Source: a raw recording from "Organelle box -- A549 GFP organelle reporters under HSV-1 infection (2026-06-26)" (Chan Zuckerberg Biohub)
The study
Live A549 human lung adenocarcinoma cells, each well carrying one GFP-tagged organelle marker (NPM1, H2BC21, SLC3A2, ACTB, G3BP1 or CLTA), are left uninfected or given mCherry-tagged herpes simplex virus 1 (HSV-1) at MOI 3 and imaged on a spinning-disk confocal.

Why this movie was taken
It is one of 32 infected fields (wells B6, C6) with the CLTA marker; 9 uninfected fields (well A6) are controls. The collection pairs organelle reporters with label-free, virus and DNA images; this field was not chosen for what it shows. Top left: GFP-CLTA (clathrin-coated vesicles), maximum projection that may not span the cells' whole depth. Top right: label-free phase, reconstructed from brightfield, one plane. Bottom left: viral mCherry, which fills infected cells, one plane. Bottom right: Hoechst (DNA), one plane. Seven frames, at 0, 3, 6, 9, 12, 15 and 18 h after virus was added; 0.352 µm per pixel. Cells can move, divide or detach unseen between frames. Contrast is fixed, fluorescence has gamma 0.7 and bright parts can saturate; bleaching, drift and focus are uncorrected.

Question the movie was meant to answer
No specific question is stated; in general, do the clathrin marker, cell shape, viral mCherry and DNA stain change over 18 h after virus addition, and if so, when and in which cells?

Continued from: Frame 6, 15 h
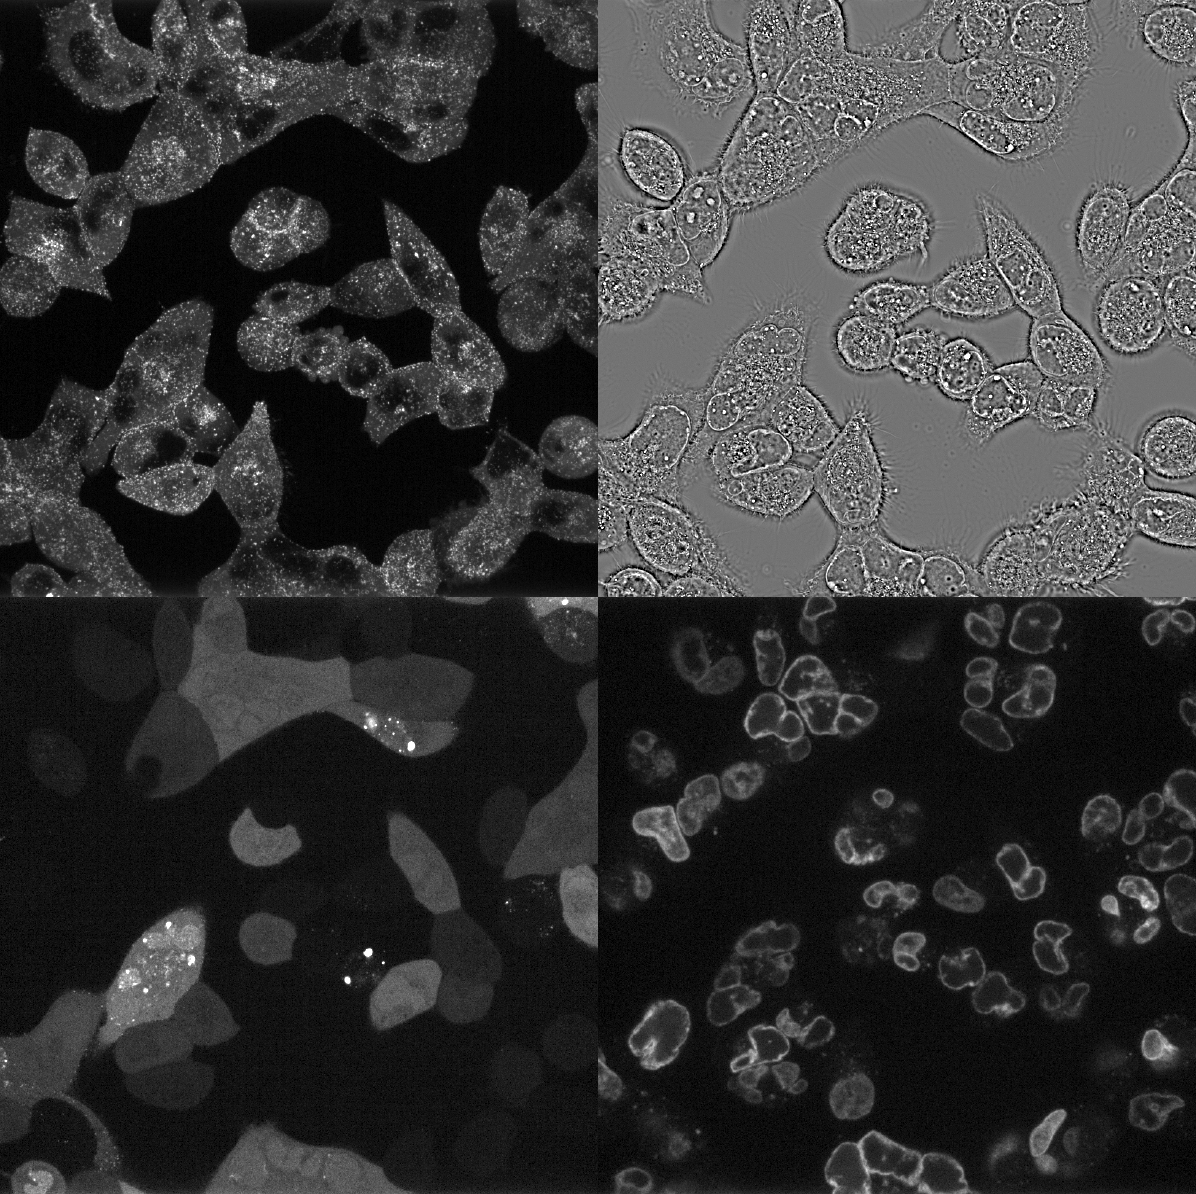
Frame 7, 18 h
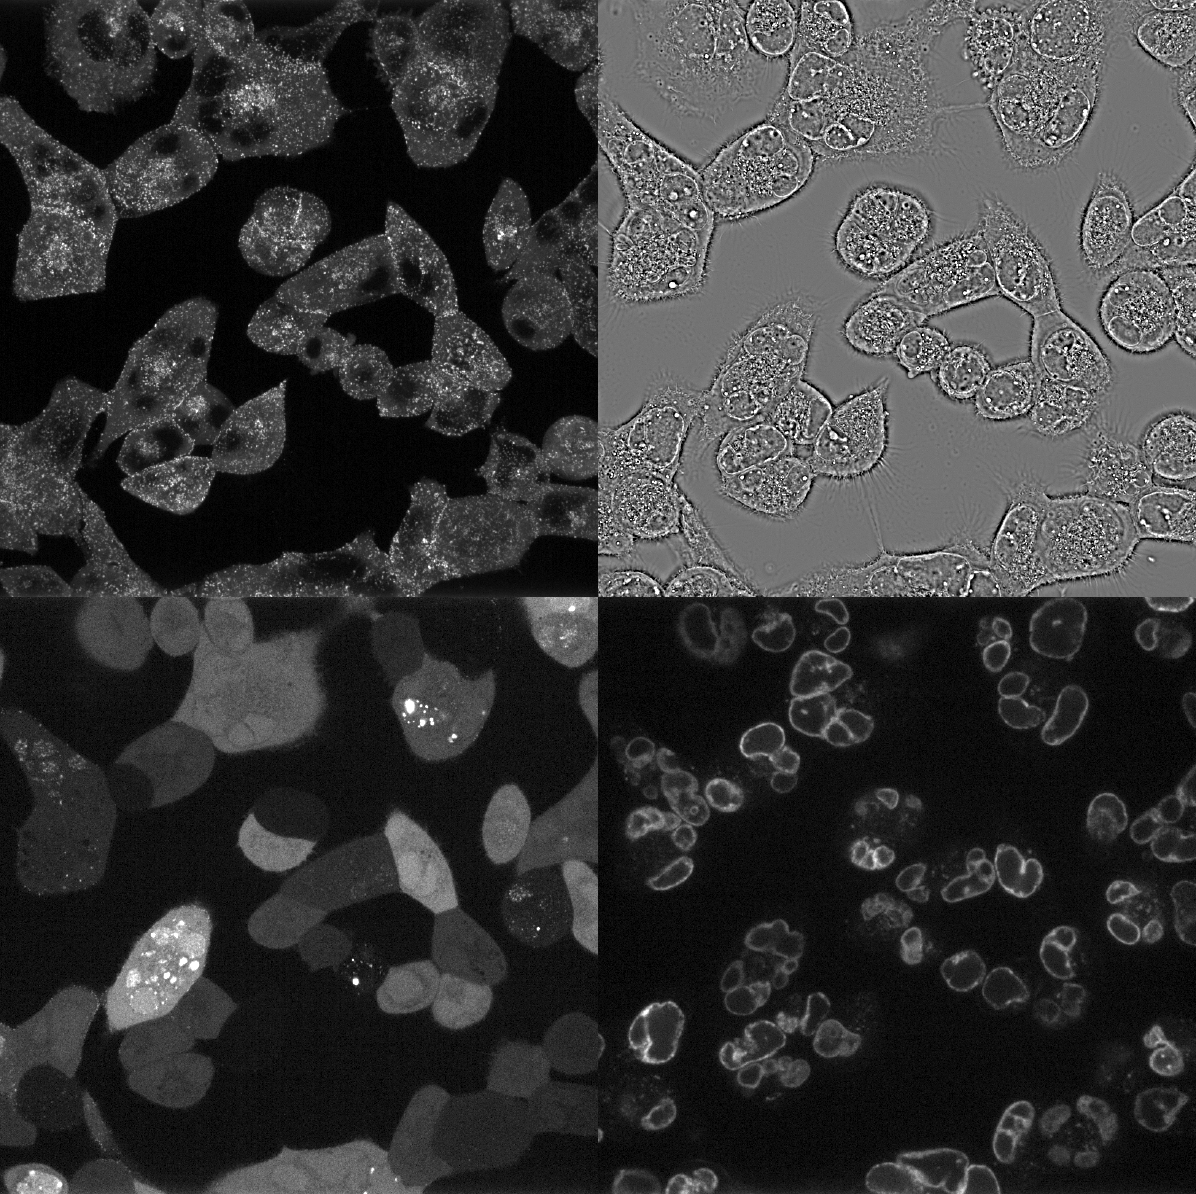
HSV-1 expression is now nearly field-wide, while new positives still appear. Viral mCherry rises sharply in the spindle-shaped cell right of centre, outlining a nucleus slightly brighter than its cytoplasm, and reaches the spread cells at the upper-left edge and much of the central arc. Most nuclei in focus have rimmed chromatin, consistent with widespread replication compartments.

The large multinucleate upper cell now yields too: it has withdrawn the arm toward its right-hand neighbours, leaving a thin thread, so late infection probably weakens adhesion there. The contracted low-field cell has pulled off its lower neighbour, leaving retraction fibres. It now carries the first trace of mCherry, just above background, so its earlier contraction probably preceded detectable expression of a late-starting infection.

In the upper right, two cells with a sharp mCherry boundary at 15 h now look like one evenly filled body with several nuclei. Cell fusion is possible, but overlap or equalised expression could explain it; the central crescent cell keeps its border.

Clathrin puncta persist even in the brightest cells, so coats remain present, but compact juxtanuclear clusters stay scarce, replaced by loose clouds of puncta. Uninfected cells keep compact clusters at 18 h. Coat turnover cannot be judged.

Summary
HSV-1 takes over the nucleus to copy its genome and uses cytoplasmic membranes to finish its particles, while clathrin coats sort cargo at the plasma membrane, Golgi and endosomes. At 0 h the A549 monolayer was nearly confluent, with clathrin puncta, compact juxtanuclear clusters and no mCherry. Cell margins pulled back slightly from 3 h, and broad gaps and rounded cells appeared by 6 h, when mCherry was barely detectable in one cell whose nucleus was already hollow. At 9 h about fifteen cells expressed it, mostly faintly, and several nuclei had chromatin pushed into a rim, probably by viral replication compartments. Expression then spread and strengthened, from about a tenth of the cell-covered area at 9 h to more than a third at 12 h and nearly 90% by 18 h, when rimmed nuclei predominated. Its uneven timing suggests asynchronous infection, though second-round spread is possible. Retraction bared about 40% of the surface by 15–18 h, and even the large multinucleate upper cell withdrew an arm by 18 h. Clathrin puncta persisted throughout, but compact juxtanuclear clusters thinned out from 6 h and were scarce by 15 h, replaced by loose granular clouds.

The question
The movie answers most of the question. Viral mCherry clearly rises, cell by cell, from 9 h (faintly at 6 h) to 18 h. DNA stain changes from filled nuclei at 0 h to rims, in a few at 6 h, several at 9 h and most by 15–18 h. Cell shape changes earliest, from 3 h and strongly by 6–9 h, including in mCherry-negative cells. Clathrin also changes: scattered puncta remain even in bright cells, but conspicuously compact juxtanuclear clusters fall from about 33 in the field at 0–3 h to about 15 at 6–12 h and 5–6 at 15–18 h. Two other infected fields, one from another well, show the same sequence. Three uninfected fields instead spread, close their gaps and keep dividing, with filled nuclei, no mCherry and persistent compact clusters, so imaging alone does not explain these changes. Those fields come from one well and began sparser, so they do not separate virus from inoculum handling at 3 h. Thicker, rounded cells may exaggerate the cluster loss, and 3 h intervals limit cell tracking and hide vesicle dynamics.

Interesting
1. Chromatin remodelling and visible reporter do not keep a fixed order. The spindle-shaped cell right of centre had a rimmed nucleus at 12 h with mCherry barely above background, then filled strongly by 15 h; the multinucleate upper cell expressed mCherry at 9 h with filled nuclei. Reporter maturation or cell-to-cell differences in replication onset could explain this. Moderately sure; image an early viral protein such as ICP8 every 15 minutes, with and without a polymerase inhibitor.

2. Retraction is partly uncoupled from expression. The low-field cell contracted from 12 h but showed only a trace of mCherry at 18 h, whereas the multinucleate upper cell expressed while spread. Pre-reporter infection, signals from neighbours or lost contacts could explain this; uninfected fields argue against imaging stress. The pattern is fairly sure, the cause unknown; compare UV-inactivated virus and conditioned medium.

3. Clathrin leaves its juxtanuclear centre while coats persist. Clusters loosen even in the still-spread upper cell, fitting Golgi dispersal in HSV-1 infection (PMC5572415), perhaps after microtubule loss, which viral ICP0 can cause (PMC2882321). Fairly sure of the loosening, unsure of the cause; co-image TGN46 and tubulin.

4. A small rounded central cell, beside the blebbing one, carries bright mCherry foci from 9 to 18 h with little diffuse signal, around a nucleus already rimmed at 9 h. It may hold aggregates, engulfed debris or a stalled infection. Low confidence; add lysosome, viability and viral-protein markers, with z-stacks.

